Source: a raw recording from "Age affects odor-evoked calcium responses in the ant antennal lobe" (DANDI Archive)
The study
The authors use volumetric two-photon calcium imaging in living clonal raider ants (Ooceraea biroi) to ask whether odour coding in the antennal lobe differs between young, nurse-like ants (about two weeks old) and older, forager-like ants (about two months old). Ants received five general odorants, two alarm pheromones or paraffin oil solvent.

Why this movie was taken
It is one of many recordings in that comparison, not chosen for what it shows. The ant is a 60-day-old clonal line B worker (ie1-DsRed, ObirOrco-QF2, 15xQUAS-GCaMP6s), given 48% propionic acid, a general odorant, triggered from 2.4 to 7.4 s. GCaMP6s reports calcium in Orco-positive olfactory sensory axons in the glomeruli. Right antennal lobe; up lateral, right anterior (may be rotated or mirrored). Top row: mean of 4 planes 25-70 µm deep; bottom: mean of 4 planes 85-130 µm deep; glomeruli elsewhere are missed. Left: fluorescence; right: dF/F against the first 3 volumes (dark grey none, brighter a rise). 40 volumes, 1.21 s apart, 0-47.18 s; 0.385 µm pixels. Planes are aligned in x and y only; depth motion can cause flicker or mottling, and bleaching slow dimming.

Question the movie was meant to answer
Does calcium in the imaged glomeruli change around the propionic acid stimulus in an older ant and, if so, where and when?

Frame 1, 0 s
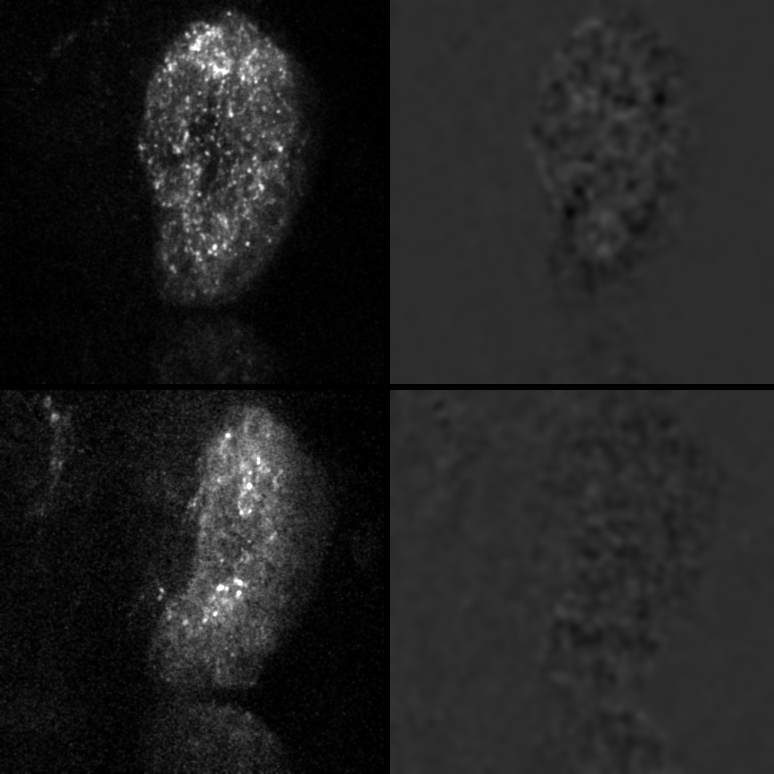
The ant's right antennal lobe, the first olfactory relay in the brain, is at rest before the odour. Olfactory sensory neurons in the antenna send axons here, and in insects generally those sharing a receptor converge on the same glomerulus. Odour-gated current through receptor–Orco channels depolarises the neurons, spikes travel to the terminals, and calcium enters there. GCaMP6s reports that presynaptic calcium, so the signal is the input to the lobe. Projection and local neurons are unlabelled.

Labelled axons fill an oval neuropil in the shallow slab and a narrower one deeper down, with bright puncta that may be dense terminals or axon bundles. The dark gaps inside the shallow neuropil are probably neurites or tracts without GCaMP. Fainter neuropil beyond the medial edge, across a dark gap, is probably part of the opposite lobe.

The experiment asks which glomeruli, if any, propionic acid recruits in this 60-day-old worker. In many insects, acids are detected largely by ionotropic receptors, which this Orco label would miss, so a weak or sparse response is plausible.

dF/F is near zero at both depths. The fine mottling, including a faintly raised medial patch, is no evidence of activity, since this volume helps define the baseline.

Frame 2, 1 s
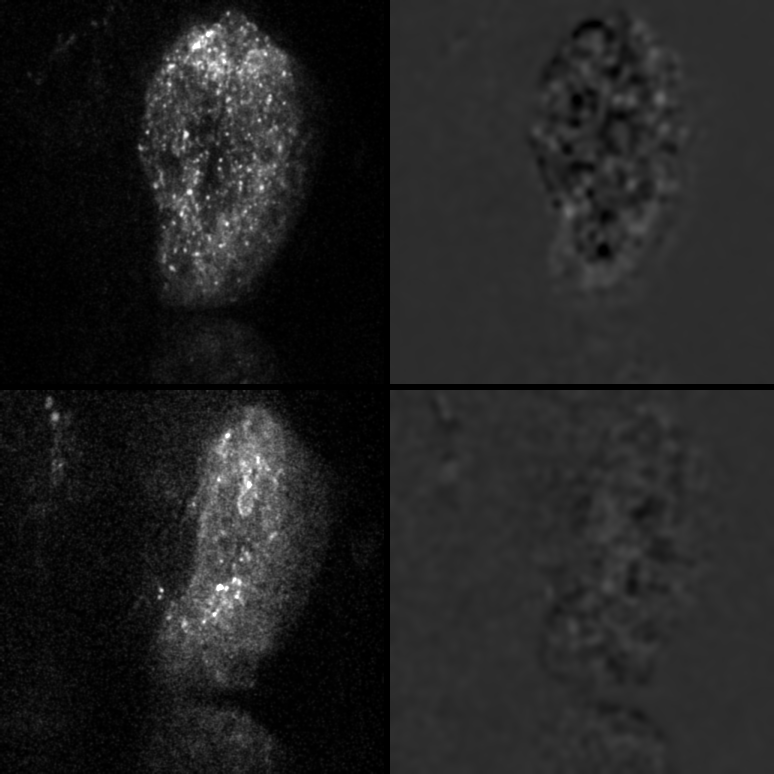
The sensory axons are still at rest, more than a second before the odour trigger, and no glomerulus shows a convincing calcium rise. The shallow neuropil is more coarsely mottled than before, but small dips and rises sit side by side instead of filling glomerulus-sized territories. The medial patch that looked faintly raised at 0 s has now fallen below baseline while the rim around it has risen slightly, which supports reading it as fluctuation and not sustained activity.

Several shallow puncta have changed in brightness or dropped out while others appeared, so the brain has probably shifted slightly in depth, perhaps with haemolymph pumping or muscle movement, bringing different terminals into the planes. Spontaneous firing of the sensory neurons could add to this, but it cannot be separated out here. The deeper neuropil changes less. This sets the noise floor: a propionic acid response should be larger, cover a coherent glomerulus and last across volumes.

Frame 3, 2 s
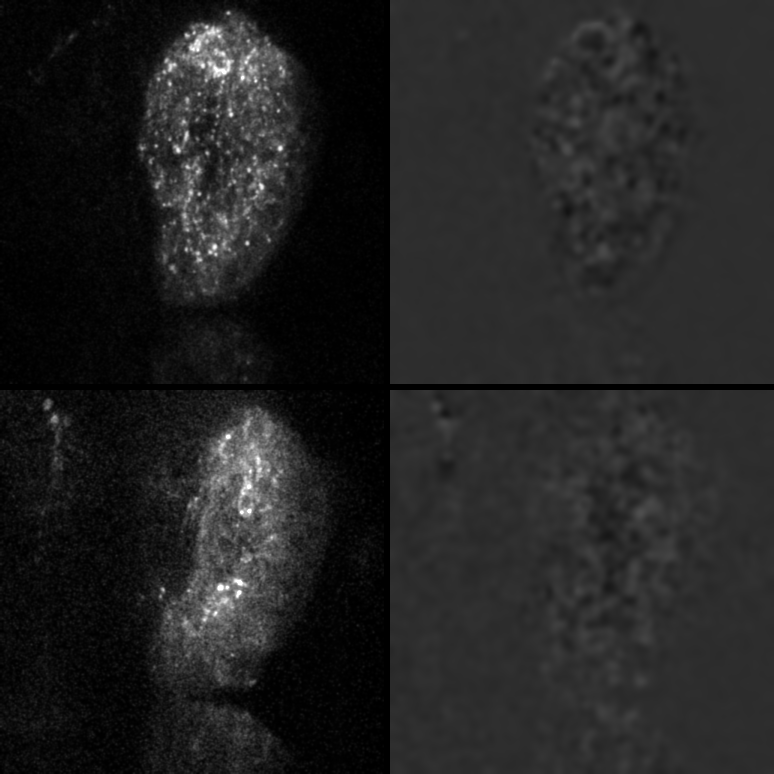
The sensory axons remain at rest as the odour is triggered at about 2.4 s, and neither slab shows a glomerulus-sized calcium rise. Odour must still reach the antenna and open receptor channels, and GCaMP6s must then respond, so silence now says nothing about whether this ant's axons respond to propionic acid.

The strong shallow mottling at 1 s has largely gone, and the faintly raised medial rim has fallen back to about baseline. A ring of bright terminals around a darker core now stands out near the lateral end, where dF/F had dipped. It may outline a glomerulus or a bundle of axons, but its quick appearance fits the brain moving back in depth better than new firing. The deeper neuropil varies only weakly, slightly lower along its middle.

One caution on the earlier noise floor: all three volumes so far define the baseline, so their fluctuations partly cancel by construction and later noise may be larger.

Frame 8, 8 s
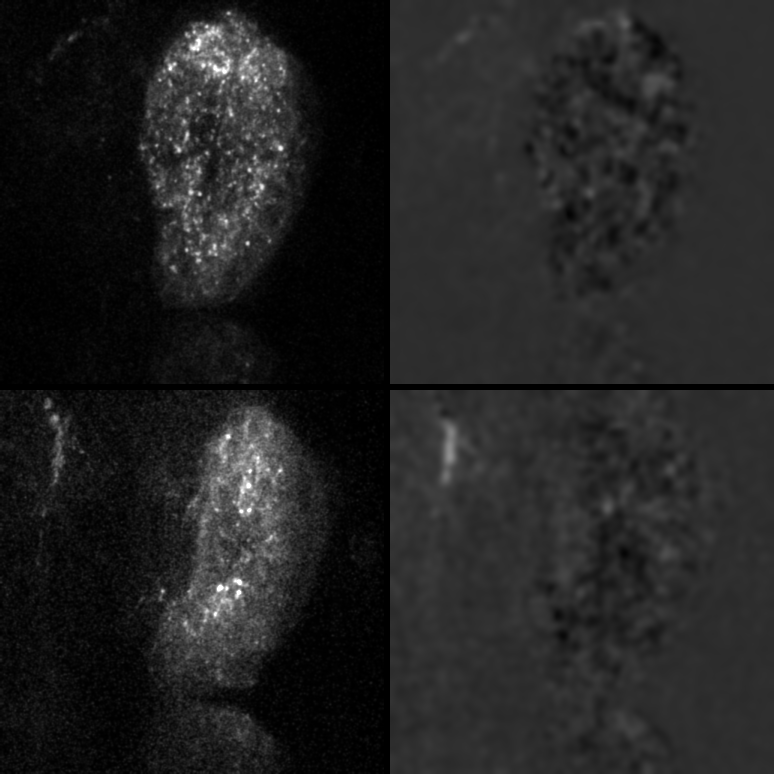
The sensory axons show no clear glomerular response to propionic acid across the odour pulse, which ended about a second ago. From 4 to 7 s, neither slab holds a convincing glomerulus-sized calcium rise. By 8 s a small shallow patch near the anterolateral edge is about 10% above baseline, and it could be a glomerulus starting to respond. But it appears as mottling strengthens across the shallow neuropil, so depth motion could equally explain it. Persistence alone would not settle that, because a lasting shift persists too; growth well beyond the mottling, and survival through a later movement, would be better tests. The deeper neuropil sits slightly below baseline along its middle, probably through motion or bleaching.

The clearest change is outside the lobe: a thin, fibre-like process posterior and lateral to it brightens from about 6 s, most strongly at 8 s, with a fainter counterpart in the shallow slab. If it is a GCaMP-bearing neurite, this could be calcium entry, perhaps linked to odour or movement. A fibre sliding into the planes would look similar, and dark spots beside it favour some displacement. It is not evidence of glomerular input.

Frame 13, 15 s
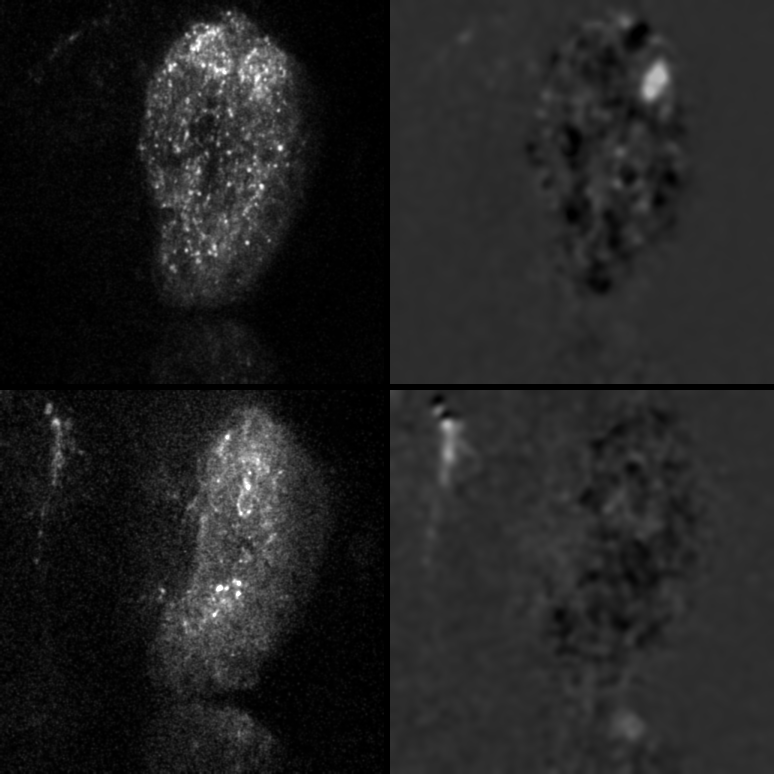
Sensory axons in one small anterolateral territory of the shallow lobe now carry a sustained calcium rise. The patch that was doubtful at 8 s stays in place and climbs from about 10% above baseline to nearly 70% at 15 s, while its cluster of terminals brightens in raw fluorescence. Input to one glomerulus, or part of one, is now the better reading. Mottling elsewhere grows over the same seconds, so a brighter cluster drifting into the planes is not excluded, but nothing else in the lobe changes nearly as much.

The rise began around 7-8 s, several seconds after the trigger, which need not mean a sluggish response: in another ant recorded with 3-hexanone under the same protocol, clear glomerular rises began only at about 6-10 s, so odour probably takes seconds to arrive. Growth continues after the trigger ended at 7.4 s. GCaMP6s's slow decay could prolong a signal but not keep raising it, so these axons are probably still being driven, perhaps by lingering acid or an offset response. Spontaneous activity remains possible. Dips beside the patch and across the lobe probably reflect drift or bleaching; inhibition is possible but unproven.

Deeper down, a weaker patch persists across the medial gap from about 10 s, possibly a glomerulus in the opposite lobe. The lateral fibre stays bright, but paired bright and dark spots at its tip favour displacement.

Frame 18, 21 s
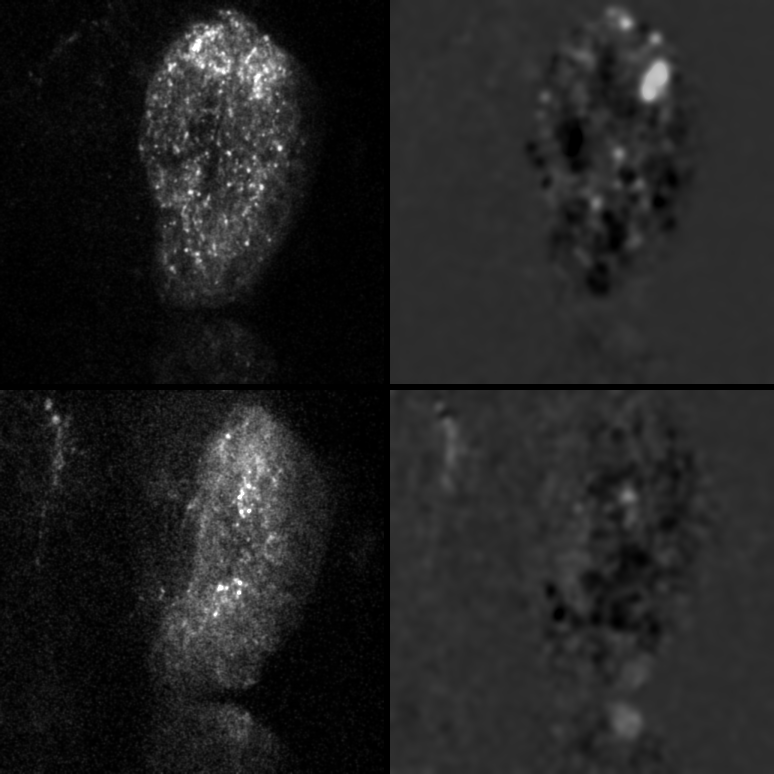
Sensory axons in the anterolateral shallow glomerulus hold high calcium over 13 s after the trigger ended, and the signal has grown by about a third since 15 s, to around 90% above baseline, although its climb is now flattening. GCaMP6s decay after a brief pulse would normally have brought it down by now, so lingering odour, continued firing, slow calcium clearance or spontaneous activity is more likely. Such persistence is not peculiar to this patch: responses to 3-hexanone in another ant, under the same protocol, were also largely maintained at this time.

The tissue also seems to be drifting in depth: deep terminals that formed a ring have become separate puncta, with a small raised spot there from 19 s, and the dips in both slabs largely keep their places. Slow drift could therefore add to the patch's growth, but its size, coherence and strength, several times any other rise in the shallow lobe's interior, favour activity.

The weak deep patch across the medial gap persists and strengthens slightly, while a fainter one appears at this lobe's medial edge from about 18 s; either could be glomerular input or drift. The lateral fibre fades, its tip flickering at 17 s as displacement would produce.

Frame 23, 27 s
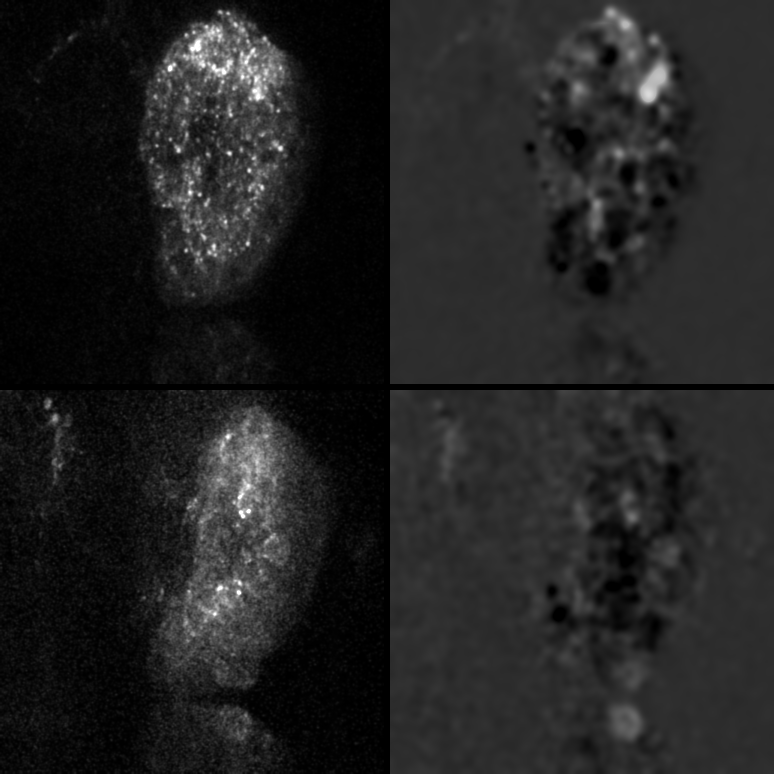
Calcium stays raised in the sensory axons of the anterolateral shallow glomerulus almost 20 s after the trigger ended, so any input there is long-lasting. From 23 s its compact patch becomes narrower and more uneven while the rim toward the lateral pole brightens. Neighbouring axons could be joining in, but drift probably contributes, because mottling also grows.

Deeper down, a rounded territory at the anterior edge becomes clearer from about 24 s, and by 27 s the patch across the medial gap is a ring. Raw fluorescence shows faint rings at both sites and at this lobe's medial edge. Sensory axons in many insects concentrate in a glomerulus's outer layer, so these are probably real glomeruli. A ring shows anatomy, though, not firing: rising calcium or depth drift into their rims could both reveal it. The pair facing each other across the gap could be matching glomeruli of the two lobes, but that is a guess.

The deep midline darkens further, probably through drift or bleaching. The lateral fibre keeps fading.

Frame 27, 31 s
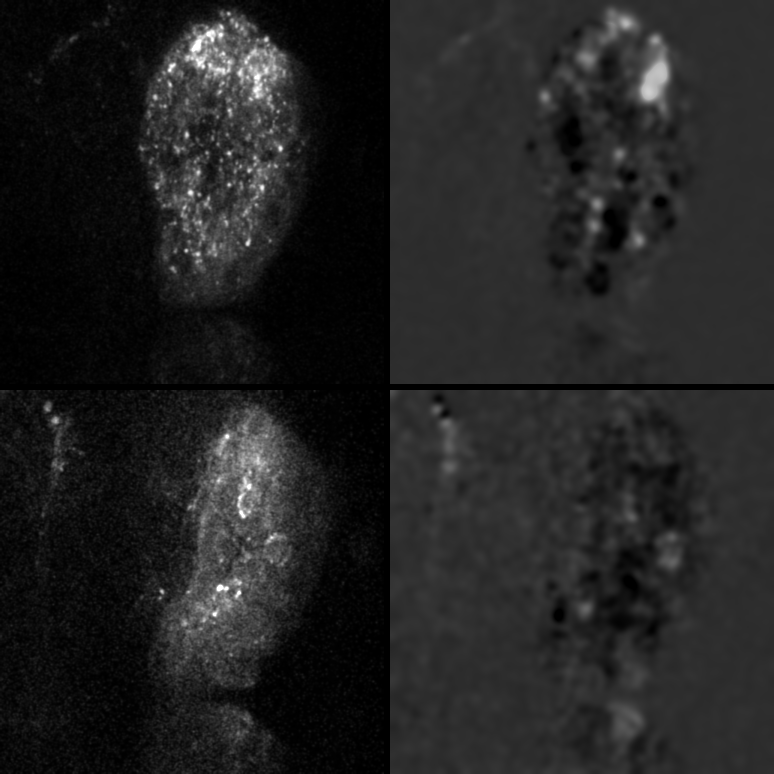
Sensory axons in the anterolateral shallow glomerulus still hold high calcium more than 23 s after the trigger ended, and the patch is somewhat fuller at 31 s than at 27 s, with a rounded cluster of terminals at the same place in raw fluorescence. The signal has, however, stopped climbing: it has stayed near 80-90% above baseline since about 19 s. A useful natural test came between 28 and 29 s, when mottling across the shallow lobe rearranged in one step, as a depth shift would produce. Deep terminals regained the ring they had lost by 21 s, although the shallow lobe as a whole did not become more like its starting state, so this was a new displacement and not a simple return. The patch barely changed across it, which favours real, prolonged input over drift, though not necessarily input caused by propionic acid.

The deeper candidates are less secure. The anterior-edge territory becomes slightly clearer, but across the medial gap the ring breaks into an uneven patch from about 28 s, and the faint patch at this lobe's medial edge weakens. The lateral fibre brightens again with paired dark and bright spots at its tip, again favouring displacement.

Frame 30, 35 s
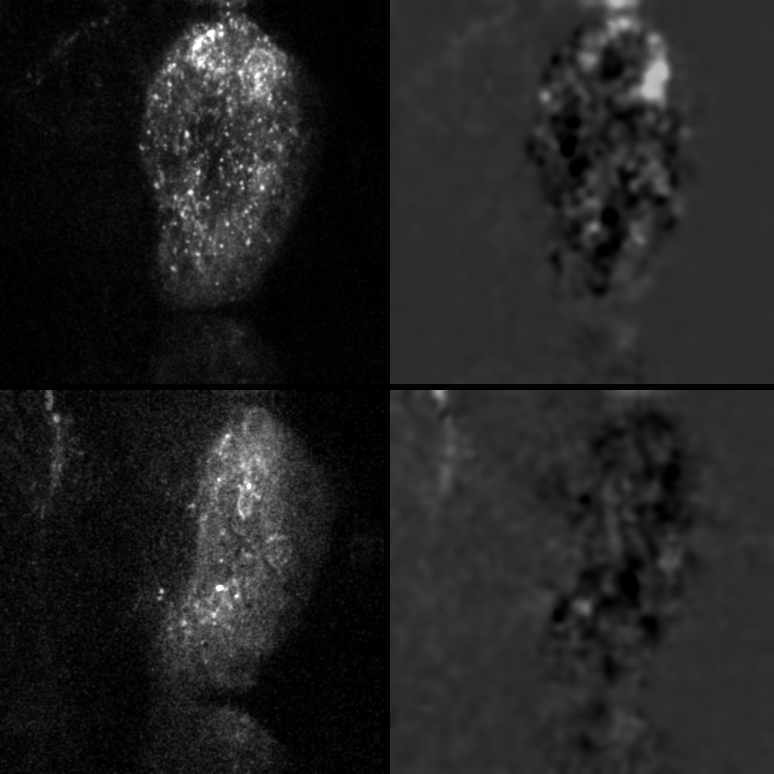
The sensory axons of the anterolateral shallow glomerulus still hold high calcium almost 28 s after the trigger ended, and the tissue around them has shifted again. Between 31 and 33 s, the mottling becomes finer and rearranges across both slabs. The brain also moved sideways by roughly 3-4 µm: what looks like a process beyond the lateral pole is a mirrored copy of the pole, filling the image edge after alignment, and not a nerve or tract. The fibre's tip lies at the same edge, so its change from dark spots to bright says little about the fibre itself.

The main patch survives this second shift and lies over part of a rounded, ring-like glomerulus in raw fluorescence. That strengthens the case for prolonged input, though not for propionic acid as its cause. Its brightest point has dimmed since 31 s while the patch as a whole is only slightly weaker, so either calcium is starting to fall or the brightest terminals have moved partly out of the planes.

The deeper candidates lose support: the anterior-edge territory dims with the shift and stays weaker, and the patch across the medial gap drops to less than half its earlier strength by 33-34 s, leaving only a faint remnant. Drift may explain much of both signals. The deep dips remain, so bleaching or lasting displacement is still likely there.

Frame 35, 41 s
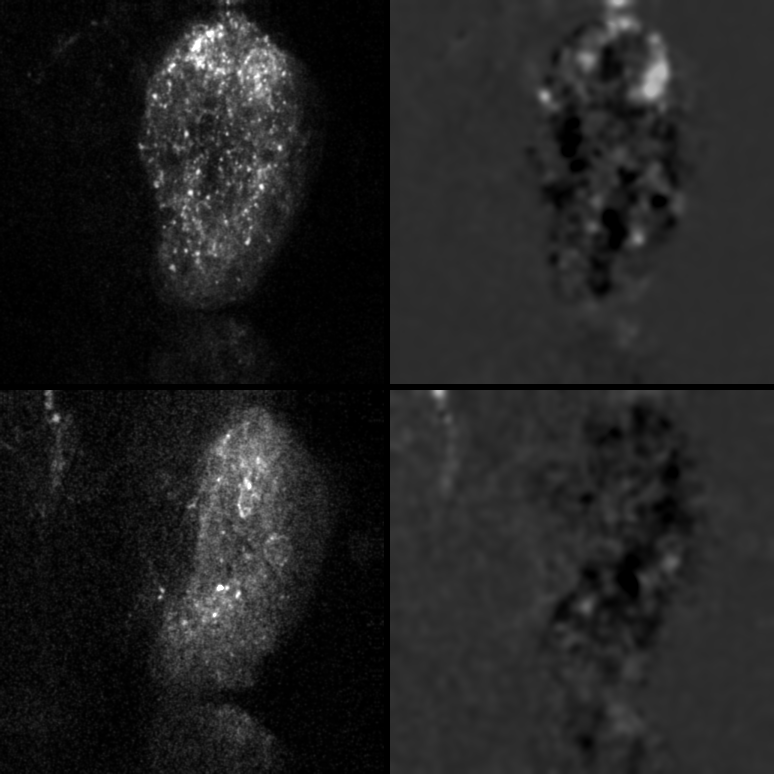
Sensory axons of the anterolateral shallow glomerulus still hold high calcium almost 34 s after the trigger ended, but the signal is now slowly falling. The patch keeps its place from 35 to 41 s while its rise shrinks from about 82% to 69% above baseline. Bleaching is an unlikely cause, because the shallow lobe as a whole has not dimmed. The decline was under way before the mottling rearranged at 40-41 s, and that step added little, so these axons are probably beginning to recover; slow drift of the brightest terminals out of the planes could contribute. A decline this slow fits continued but weakening input, lingering odour or slow calcium clearance better than GCaMP6s decay after a brief pulse. The lateral fibre's tip changes again, but it lies at the aligned image edge and cannot be read as firing.

Deeper down, the anterior-edge glomerulus keeps its ring in raw fluorescence, but its dF/F stays weak and changes with the shifts, so it gives little evidence of input. Only a faint trace of the patch across the medial gap remains. No new glomerulus is clearly recruited, and the persistent deep dips still fit bleaching or displacement.

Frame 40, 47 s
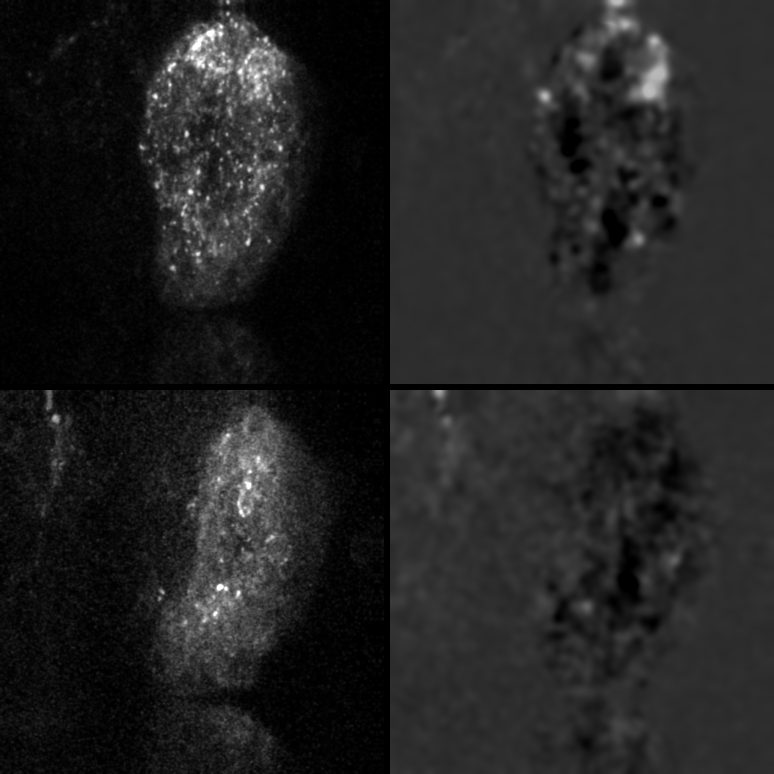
Sensory axons of the anterolateral shallow glomerulus end the recording with calcium still well raised, almost 40 s after the trigger ended, but partly recovered. The slow decline seen by 41 s continued to about 61% above baseline at 46 s, roughly a third below the plateau; a small rebound in the last volume comes as the tissue moves again and is probably not new input.

Deeper down, the anterior-edge spot stays weak, and its ring in raw fluorescence is less complete at 47 s. The patch across the medial gap is now barely above noise, so neither is secure evidence of input.

Overall, one glomerulus in this older ant, or part of one, probably received prolonged input that emerged at 7-8 s, plateaued from about 19 to 33 s and then slowly declined. A start several seconds after the trigger and a long decay also mark the clear 3-hexanone responses of another ant in this series, so they are compatible with an odour response, although this patch climbs more slowly. In a second propionic acid recording of this same ant, no comparable patch appears. Its planes match these only partly, but that leaves spontaneous activity, a response that failed to repeat, or displacement open, and propionic acid unproven as the cause.

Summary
Olfactory sensory neurons carry odour signals from the ant's antenna to antennal lobe glomeruli. GCaMP6s in their Orco-positive axons reports presynaptic calcium, the lobe's input. In insects generally, axons sharing a receptor converge on one glomerulus, so odour input should appear as a compact territory.

The axons were quiet through 2 s, and no clear glomerular rise appeared during most of the 2.4-7.4 s trigger. An anterolateral patch in the shallow slab emerged at 7-8 s, reached nearly 70% above baseline at 15 s and 90% at 21 s, plateaued until about 33 s, then fell to about 60% by 46 s. It lies over part of a ring-like, probable glomerulus. Weaker deep candidates, including one across the medial gap, were clearest around 21-30 s and then faded.

The brain also moved, notably at 28-29 s in depth and at 31-33 s, when it shifted sideways by roughly 3-4 µm as well. The apparent process beyond the lateral pole after 33 s is a mirrored image edge left by alignment, not tissue. Persistent dips elsewhere probably reflect displacement or bleaching rather than proven inhibition.

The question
The movie answers partly. Calcium probably rose in one shallow anterolateral glomerulus of this older ant: absent at 0 s, doubtful at 8 s, strong at 21 s, and lower but still raised at 47 s. The compact patch at 21 s, several times stronger than any other rise in the shallow lobe's interior, and its survival through two abrupt shifts are the best evidence for activity. Its slow growth ran alongside lobe-wide drift, so some contribution from displacement remains likely.

The movie does not show that propionic acid caused the rise. The timing is compatible: in another ant given 3-hexanone, clear responses also began 4-8 s after the trigger and decayed over tens of seconds. But a second propionic acid recording of this same ant shows no comparable patch, nor does its ethanol recording, although the planes match only partly, and no solvent trial was compared. Acid-tuned neurons can also lack Orco, as in the cockroach (PMC9065313). No widespread response appeared, but unsampled glomeruli could have responded. One ant cannot show an effect of age.

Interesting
1. The anterolateral axons kept calcium raised for almost 40 s after the trigger, losing only about a third of the plateau. Lingering acid, prolonged firing or slow calcium clearance could explain this. I am moderately confident in activity but not in its cause, because the patch did not recur in the ant's other acid recording. Measuring odour at the antenna, matching planes across repeated solvent and acid trials, and recording antennal spikes would separate these.

2. A deep patch across the medial gap rose from about 10 s, was clearest at 21-30 s and dropped with the 31-33 s shift, which the main patch survived. It may be a glomerulus of the opposite lobe, but confidence is low, because drift could do the same. Imaging both lobes with three-dimensional registration against the DsRed signal, if it labels stable structures in this tissue, would test it.

3. A fibre outside the lobe brightened from about 6 s, during the trigger, peaked near 10 s and then faded. Thin processes in a similar place brighten at about 8-10 s in two other ants given propionic acid, yet dim in this ant's own repeat. It could be a labelled neurite active with odour or movement, or a structure displaced when the ant reacts. Tracing it anatomically and filming antennal movement during odour and solvent trials would help.

